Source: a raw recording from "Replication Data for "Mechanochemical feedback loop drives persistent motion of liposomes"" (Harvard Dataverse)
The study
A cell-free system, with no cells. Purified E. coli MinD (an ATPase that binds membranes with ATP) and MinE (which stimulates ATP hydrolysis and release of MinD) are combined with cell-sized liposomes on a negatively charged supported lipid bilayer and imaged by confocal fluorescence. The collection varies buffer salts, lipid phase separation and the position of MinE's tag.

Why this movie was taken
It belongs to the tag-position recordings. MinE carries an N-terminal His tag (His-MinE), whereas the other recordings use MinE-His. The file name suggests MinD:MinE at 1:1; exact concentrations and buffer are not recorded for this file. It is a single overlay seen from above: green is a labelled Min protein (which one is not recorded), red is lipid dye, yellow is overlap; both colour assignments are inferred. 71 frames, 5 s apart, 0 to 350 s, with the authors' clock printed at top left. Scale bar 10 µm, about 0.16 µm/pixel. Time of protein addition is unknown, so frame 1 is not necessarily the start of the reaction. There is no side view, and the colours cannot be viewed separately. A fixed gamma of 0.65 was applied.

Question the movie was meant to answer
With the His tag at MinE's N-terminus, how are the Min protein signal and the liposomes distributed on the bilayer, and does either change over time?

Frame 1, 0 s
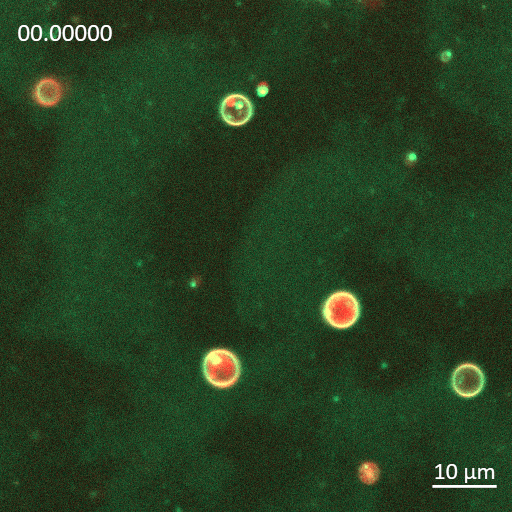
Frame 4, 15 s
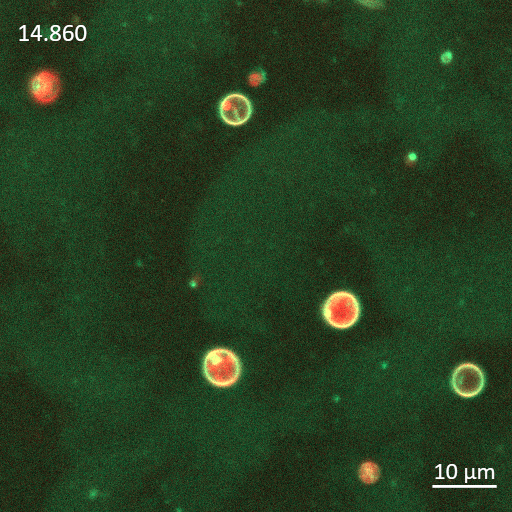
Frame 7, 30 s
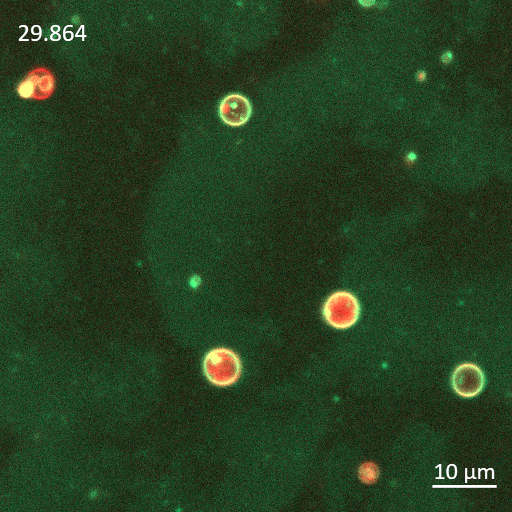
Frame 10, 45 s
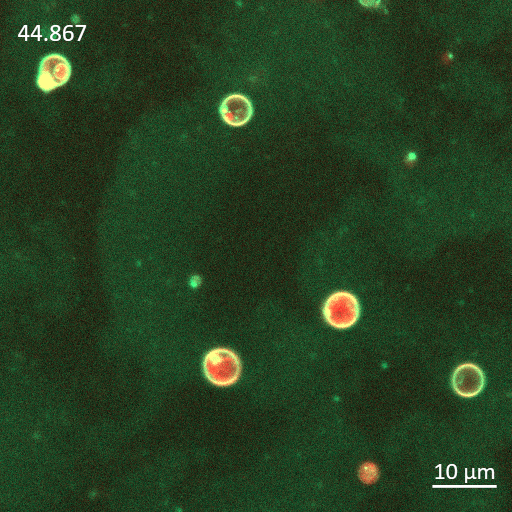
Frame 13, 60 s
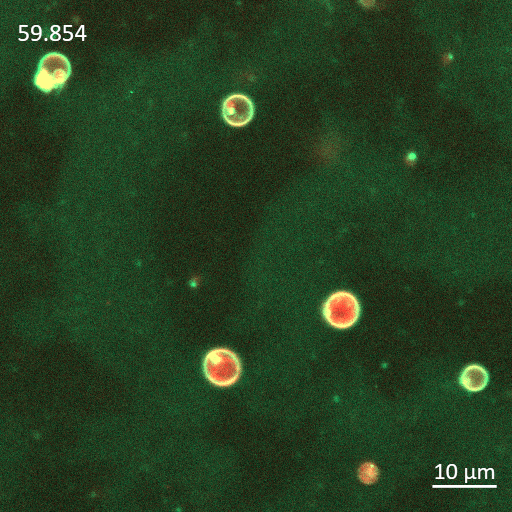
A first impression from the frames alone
Small vesicle misses one bilayer pass, then switches almost all-or-none once per cycle. The vesicle carries a Min coat at the start, loses it by about 40 s, stays Min-poor while the next bilayer wave passes, and regains a full coat near 120, 195, 260 and 325 s. Each onset takes about 5 s or little more, and lipid signal was steady at the onsets examined. The first gap spans about two bilayer cycles; later intervals are 65-75 s, slightly longer than the 62-65 s bilayer cycle. Inference: a small membrane with a binding threshold can act as an excitable or weakly coupled oscillator, so it can skip a beat (2:1 response) and then follow 1:1. Cooperative MinD binding is established; beat skipping by single vesicles beside a Min wave is not mentioned in the background.

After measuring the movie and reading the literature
Small vesicle switches on and off, skipping one wave
One fixed vesicle about 2 micrometres wide took on a nearly full Min protein coat during five of six protein waves on the bilayer beside it and almost none during the other one; a second small vesicle followed three waves and then stopped responding, and why either fails is not established.

What could not be tested comes first: one movie, six waves, one green protein of unknown identity, one optical view. No other movie in the set is fast enough (0 of 4), and the one available test of weak drive in the target did not support it.

Min waves cross the bilayer about every 64 s. Near the upper right sits a stationary vesicle about 2 µm across. Its body carries either a full green coat or almost none: coated on 5 of 6 waves, nearly bare on the second. The missed pass reached 17 units against 93-129 on the others, while the bilayer around it rose from 24 to 31. Lipid signal and position stayed steady, so it neither left nor jumped in focus. A coat outside the optical section cannot be excluded. The observation stands.

The interpretation stands only in part. Steep switching is seen in 2 of 7 stationary lipid-bearing vesicles. Skipping and then resuming is seen in 1 of 7, once. A 2:1 ratio is not shown, and the claimed longer vesicle period disappears when both are measured over the same interval (68 against about 66 s).

The second vesicle followed three waves, then failed on three weaker ones (ring peaks 35, 33, 32, then 31, 30, 30). That suggests a threshold on wave strength, but strength falls together with time, bleaching and possible depletion. In the target the missed wave is the lowest in every full ring, within error of one that worked, and is lowest in 0 of 8 directions. A nearby spot was also weak on that pass although its own ring was not at its lowest. A recovery time fits one fact, the fastest onset after the longest rest, but rest intervals overlap in the target (24 s failed, 23 s worked) and run the wrong way in the second vesicle (20 and 22 s worked, 27 s failed). The cause is therefore open. Cooperative MinD binding is established; its role here is inferred.

The record does not mention the effect and the source paper could not be reached. The nearest paper opened, PMC7986748, shows vesicle membranes deforming in step with Min oscillations; PMC8175580 shows facing membranes in phase, antiphase or decoupled. Nothing read describes a vesicle outside which waves pass and which drops one. What is new is small: one dropped wave, and one vesicle that ceased to respond. Many vesicles of known size, at 1-2 s per frame in a z-stack with both proteins labelled and wave strength varied, would decide.

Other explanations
1. Weak or marginal local drive (about 30%): evidence for and against as above; best fit to the second vesicle, poor fit to the target.
2. Refractory or excitable vesicle with a recovery time (about 30%). For: after the longest rest (84 s) the target lit only 4 s after the local wave's mid-rise, against 10-15 s after 38-44 s of rest. Against: time from coat loss to the next wave's mid-rise was 24 s on the missed pass but 32, 23 and 28 s on passes that worked; the second vesicle answered after 20 and 22 s and failed after 27 s.
3. Independent, weakly coupled oscillator (about 10%). For: onset delays vary, 4-15 s. Against: later onsets each follow a bilayer rise, and the second vesicle stays off from about 177 s.
4. Perturbation by floating vesicles or changed contact with the bilayer (about 15%). For: lipid-bearing objects cross nearby in frames 7, 8 and 16; a shared weak response 3.5 µm away would fit a local disturbance. Against: steady lipid and position; passers in frames 45 and 61 precede no skip.
5. Imaging artefact (about 10%), chiefly a coat lying outside the single optical section during the missed pass. Against: steady red and fixed bright spot. There is no z-stack to exclude it.
6. Something else, about 5%.

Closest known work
Nearest opened: PMC7986748 (passages only): MinDE on flat vesicles and tubes on a supported bilayer; membrane area fluctuates in synchrony with MinD oscillation. Same: vesicle membranes exposed to Min waves from outside. Differs: deformation is the subject; no missed waves in the passages read. Left as new: one small vesicle dropping one wave and resuming, and a second ceasing to respond.
PMC8175580 (opened, passages): two facing flat membranes couple through bulk, in phase, antiphase or decoupled depending on height. Same: membranes sharing one bulk can lose one-to-one correspondence. Differs: large flat membranes, no small vesicle.
PMC6823393 (opened, passages): pulsing Min binding inside liposomes, with mode transitions and declining amplitude. Differs: enclosed, no outside wave.
PMC9177070 (opened, passages): Min pulsing, standing and travelling waves in artificial cells, with hysteresis. Differs: enclosed, no neighbouring membrane.
Not opened, abstract openings only: PMC5473585, PMC8155659, PMC3854456.

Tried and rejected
- Lipid loss or focus jump during the skip: rejected, red is flat.
- Bilayer skipping the wave: rejected, it rises in all eight sectors at 60-80 s.
- Longer vesicle period: not supported at 5 s sampling.
- Local wave height as cause in the target: came out against or inconclusive; lowest in full rings within error, lowest in 0 of 8 sectors.
- Recovery time as sole cause: intervals overlap in the target and run the wrong way in the second vesicle, though the shortest delay after the longest rest fits it.
- Skipping as a general rule: rejected. In a screen of 36 distinct positions most bilayer spots follow each pass with graded decline. Of the other 5 stationary vesicles, three large ones and one small bright one (x 411, y 157) keep their coat without switching; the red-filled one (x 368, y 473) brightens green once, at 310 s, with a fall in red and a change in size.
- A position at x 357, y 44 gave 0.05, 0.05, 1.06, 1.11, 0.35, 0.36; it was not examined further and is not counted.
- Projection, averaging, excerpting: the file is a rendered single-view overlay with no sign of averaging recorded. Gamma is monotonic and cannot make a two-level signal vanish for one pass. The bright spot reaches 254 in display value, so its height is clipped; the coat was measured on the body, whose mean with ring is about 160 of 255. 5 s sampling cannot hide a coat that lasts 25-30 s. A coat outside the optical section remains possible. The 350 s excerpt gives only six passes.

